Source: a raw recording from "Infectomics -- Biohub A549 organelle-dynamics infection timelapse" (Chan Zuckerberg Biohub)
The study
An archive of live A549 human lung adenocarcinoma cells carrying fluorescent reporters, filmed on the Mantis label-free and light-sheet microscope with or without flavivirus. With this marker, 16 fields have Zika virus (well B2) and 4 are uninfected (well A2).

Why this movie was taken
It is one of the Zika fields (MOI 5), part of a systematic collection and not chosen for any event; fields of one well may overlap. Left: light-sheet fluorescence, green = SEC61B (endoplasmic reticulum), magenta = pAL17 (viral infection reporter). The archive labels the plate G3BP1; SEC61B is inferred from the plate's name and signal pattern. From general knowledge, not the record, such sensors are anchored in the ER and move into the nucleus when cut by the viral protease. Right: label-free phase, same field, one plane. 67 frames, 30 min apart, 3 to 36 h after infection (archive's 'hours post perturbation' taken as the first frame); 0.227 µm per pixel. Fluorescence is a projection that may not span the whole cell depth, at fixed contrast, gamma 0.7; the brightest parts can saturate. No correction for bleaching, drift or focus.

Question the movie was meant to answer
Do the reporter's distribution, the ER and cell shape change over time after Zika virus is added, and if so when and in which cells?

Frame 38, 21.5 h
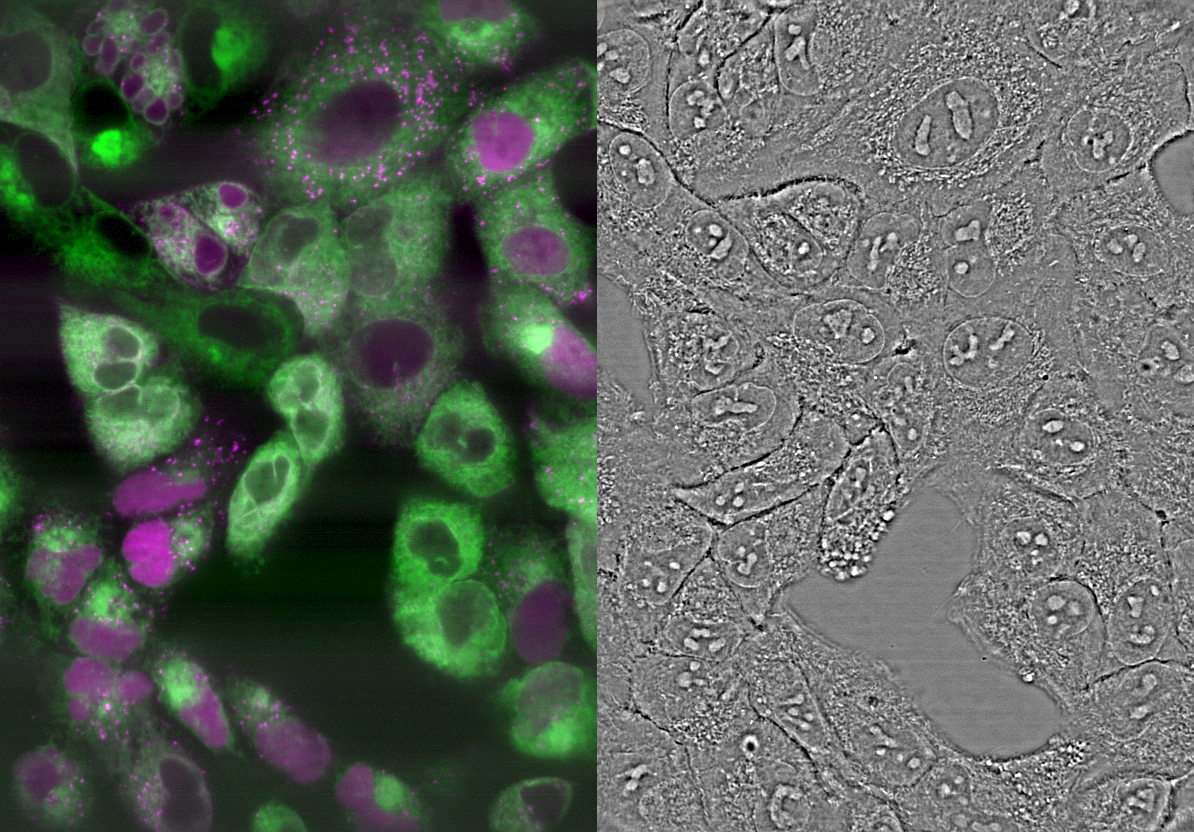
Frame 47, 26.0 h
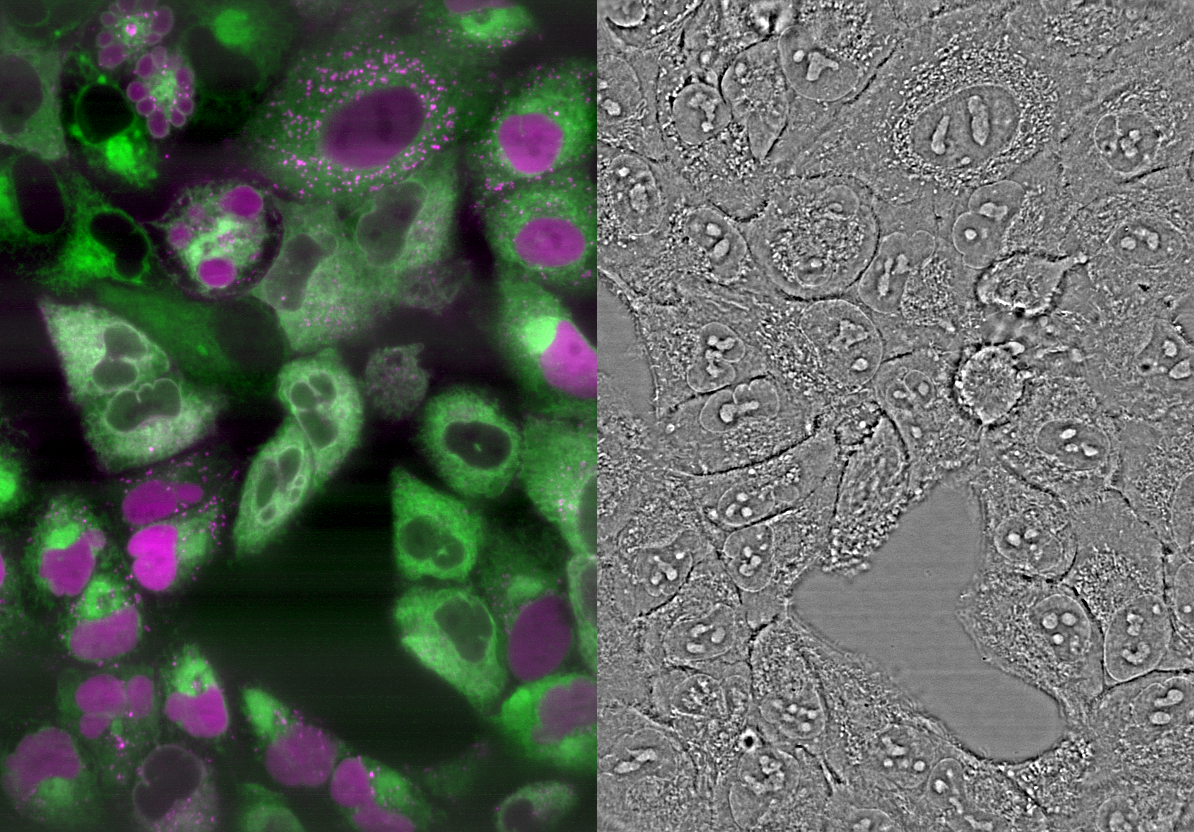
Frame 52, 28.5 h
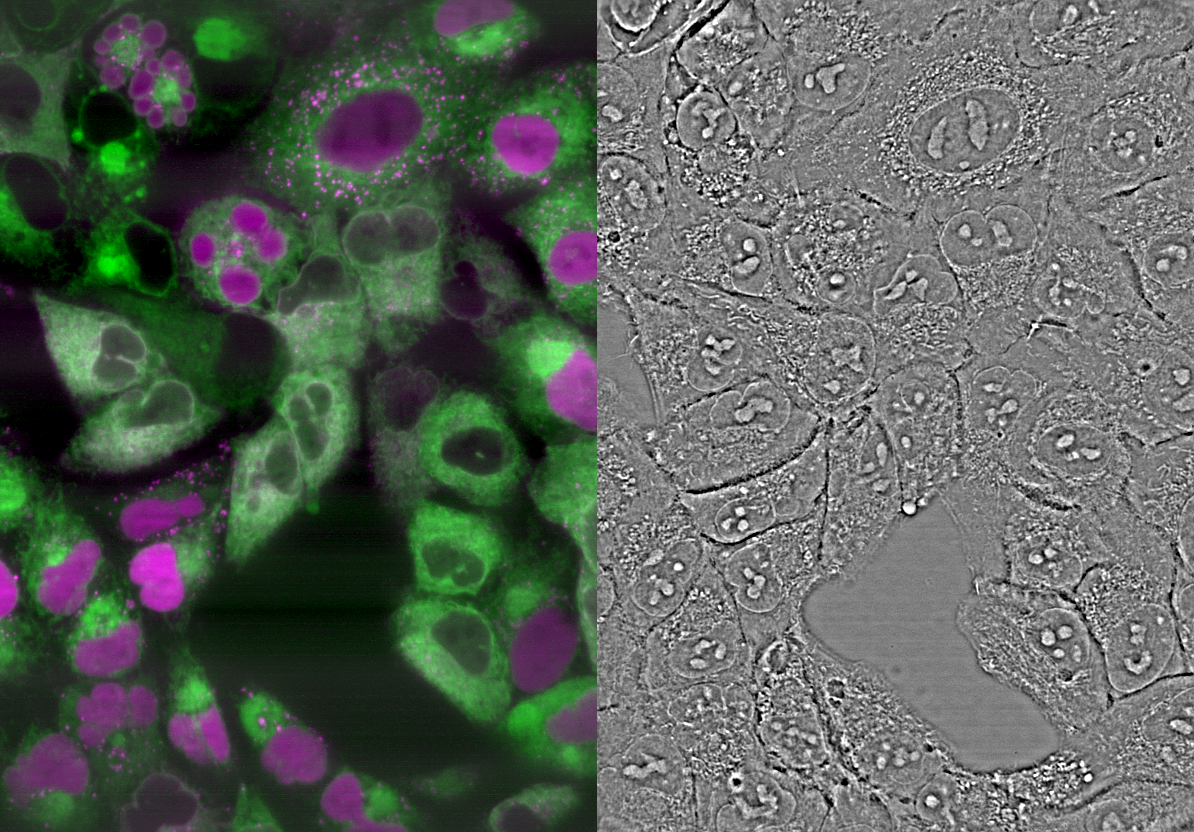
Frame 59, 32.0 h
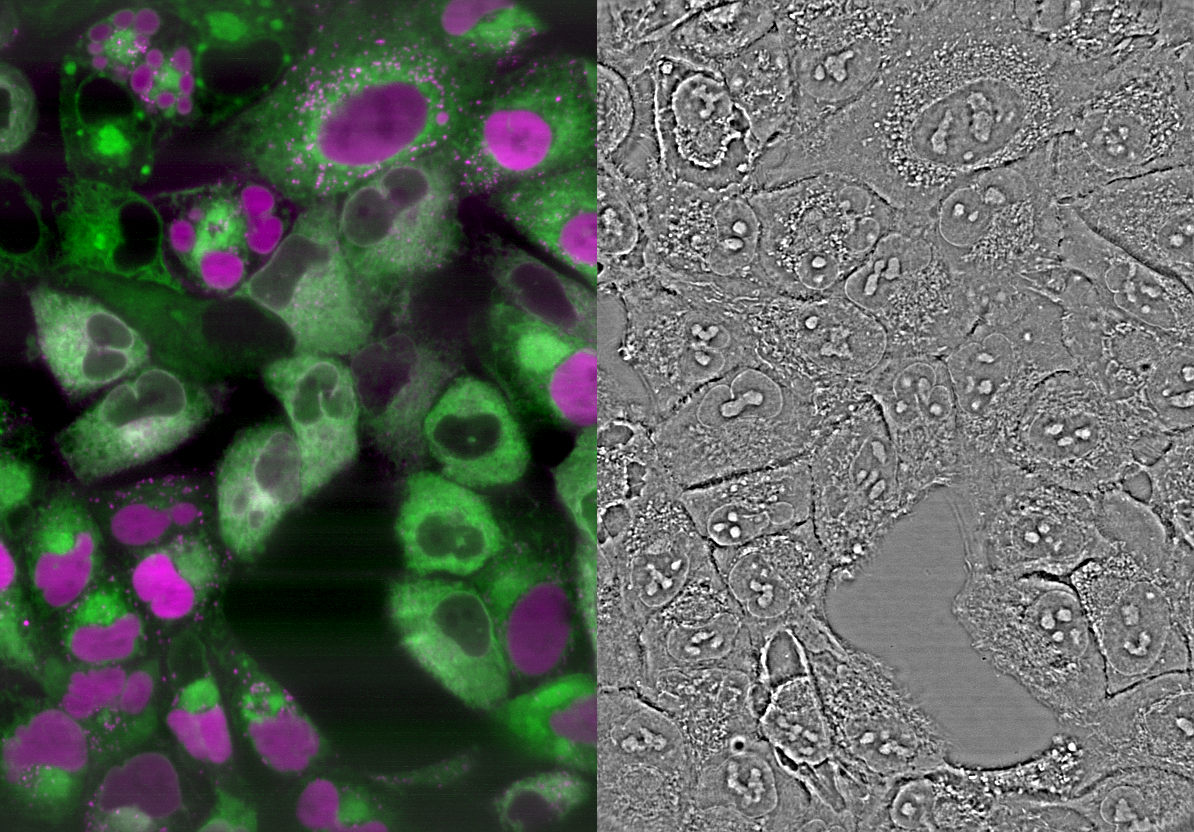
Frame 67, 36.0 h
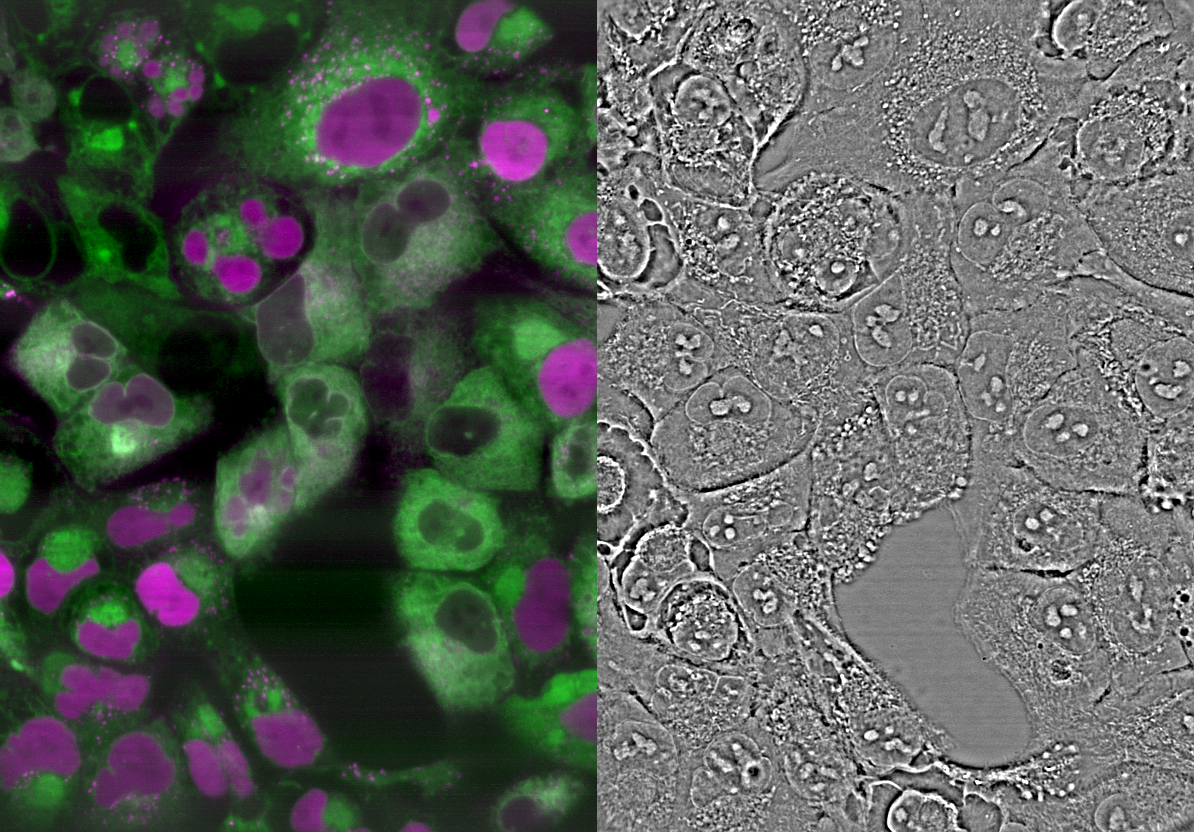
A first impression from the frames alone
Sister cells disagree about viral protease activity, while cousin cells may agree in timing. In each pair one sister's nucleus fills with pAL17 and the other stays low to the end. The two mothers entered mitosis within the same half hour and looked alike in SEC61B and pAL17, so they may themselves have been sisters. Their responding daughters then rise within about 3 h of each other. The discordance is seen; the family relation is a guess. Unequal inheritance of viral genomes or ER replication sites at division, later separate infection, or a different antiviral state could each explain it.

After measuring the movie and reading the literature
Some sister cells show Zika reporter hours apart
In 4 of 8 hand-traced pairs of sister cells exposed to Zika virus, the two daughters showed the viral protease signal at least 2.5 hours apart or only one showed it before filming ended, whichever cut-off was used, but this was no more or less than expected from other cells of the same field.

What the evidence does not support comes first. No test here reaches the cause of sister disagreement, and the one lineage test that could be run came out negative: within each field, true sisters were about as far apart in onset as the same cells re-paired (p 0.19-0.41). My earlier hint that sisters are more alike came from mixing fields and is withdrawn. Sisters in uninfected fields were not traced.

The observation itself is partly confirmed. Two mothers divide together at 12 to 12.5 h, and their four daughters can be followed to 36 h. In the right pair one daughter's ER-corrected nuclear reporter rises from 0.04 to 0.63-0.76 while its sister's ends at -0.06. In the left pair one rises to 0.45 while the other reaches 0.21. Nine uninfected nuclei span 0.06 to 0.36, so the right responder is clear and the left one marginal on that measure alone. Both responders also gather SEC61B into a perinuclear focus, an independent sign. But the left silent sister starts to do so as filming ends, as a merely slower cell would. Both responses are weak.

In all, 8 sister pairs were traced in five Zika fields of one well. Four are at least 2.5 h apart, or one-sided at the end, at every threshold. Three are one-sided at 36 h, including the main left pair, whose lag could be near zero. The clearest is in 002002: born at 3-3.5 h, one sister responds from 21-24 h and the other not by 36 h. The other pairs are 0 to 4.5 h apart depending on threshold. Pairs were chosen because they were easy to see, and nuclei were marked by hand.

Projection and averaging could contribute: the projection may miss part of a nucleus or lay ER over it, and the uninfected spread shows how much. It is unlikely to produce a rise over hours in one of two touching cells in the same frames, but could shift onset times. Excerpting at every second to fourth frame blurs them further.

The agreement of cousins is not supported: kinship is unseen and the two responders differ by 3 to 4.5 h.

The best explanation, inferred, is ordinary asynchrony of early infection, which division does not abolish. Unequal inheritance, separate infection, antiviral state and reporter content all remain open. The nearest paper I opened follows Zika in A549 with a similar sensor and times single cells (PMC5850402). What is left as new is a small count of sister pairs. Tracing every division in all 16 fields, with uninfected sisters as the noise floor, would settle whether lineage matters.

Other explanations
(1) Unequal inheritance of viral genomes or replication sites: possible contributor, about 25%; needs viral RNA labelling, not available. Diverging pairs were born at about 3, 6.5-9.5 and 12 h, near-concordant ones at about 8.5-12 h, so birth time does not sort them. (2) Separate or later infection of one daughter: about 30%; cannot be separated from (1). (3) Different antiviral state: about 10%; no readout. (4) Reporter content or threshold: about 20%; 000002 sisters already differ at 8 h (325 against 226) and 003001 changes class with threshold. It does not readily explain the SEC61B focus in the main responders. (5) Projection, haze or focus: about 10% for the main left pair, under 5% for the main right and 002002 early pairs. The projection may miss part of a nucleus or add ER from above it, and uninfected nuclei give an excess up to 0.36. (6) Cousins agreeing in timing: not supported; kinship unseen, onsets 3-4.5 h apart. A third nearby mother's two daughters (divided about 10 h) end at 0.31 and 0.33, inside the uninfected range, so they cannot be called responding or silent with confidence.

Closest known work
Nearest: PMC5850402 (opened in passages): live A549 and other cells with a Zika NS2B-NS3-cleaved NLS-GFP reporter; nuclear entry first seen in individual cells at 8-9.5 h. Same virus, cell line and kind of sensor. The passages returned contain no sister comparison; mitosis appears only as a possible use. New here: onset timed in 8 sister pairs. PMC9640912 (opened in passages): dengue reporter with ER marker in U2OS, onset about 8 h, half-maximum about 14 h; no sister comparison in passages returned. PMC8776252 (opened in passages): fixed-cell SARS-CoV-2 RNA heterogeneity, including A549-ACE2. PMC8402812 (opened in passages): review of infection variability. PMC4697819 (opened in passages): phage P22 episome inherited by one daughter bacterium. PMC6418128 (abstract only): correlated transcription in uninfected sister stem cells. Ten searches found no paper timing flavivirus onset in filmed sisters (36 and their result lists); absence from a title-and-abstract search is weak evidence.

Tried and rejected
Withdrawn from my first draft: 'sisters tend to be closer than unrelated cells' (p 0.045, and 0.003 with three pairs called silent by eye). It rested on shuffling across fields, on 003001's onset set by eye, and on cells judged silent by eye; within fields it vanishes. Also withdrawn: '4 of 4 other movies', because 003001 depends on threshold. Raw nuclear red alone: misleading in bright ER. Positive-area fraction per field: reads 8-11% at the start in several fields, including the uninfected one, so it is not a measure of infection. Field overlap: no convincing match. Nuclear lobing versus late response: by eye only, not pursued. Not run: tracing sisters over time in uninfected fields; blinded or complete tracing of all divisions.

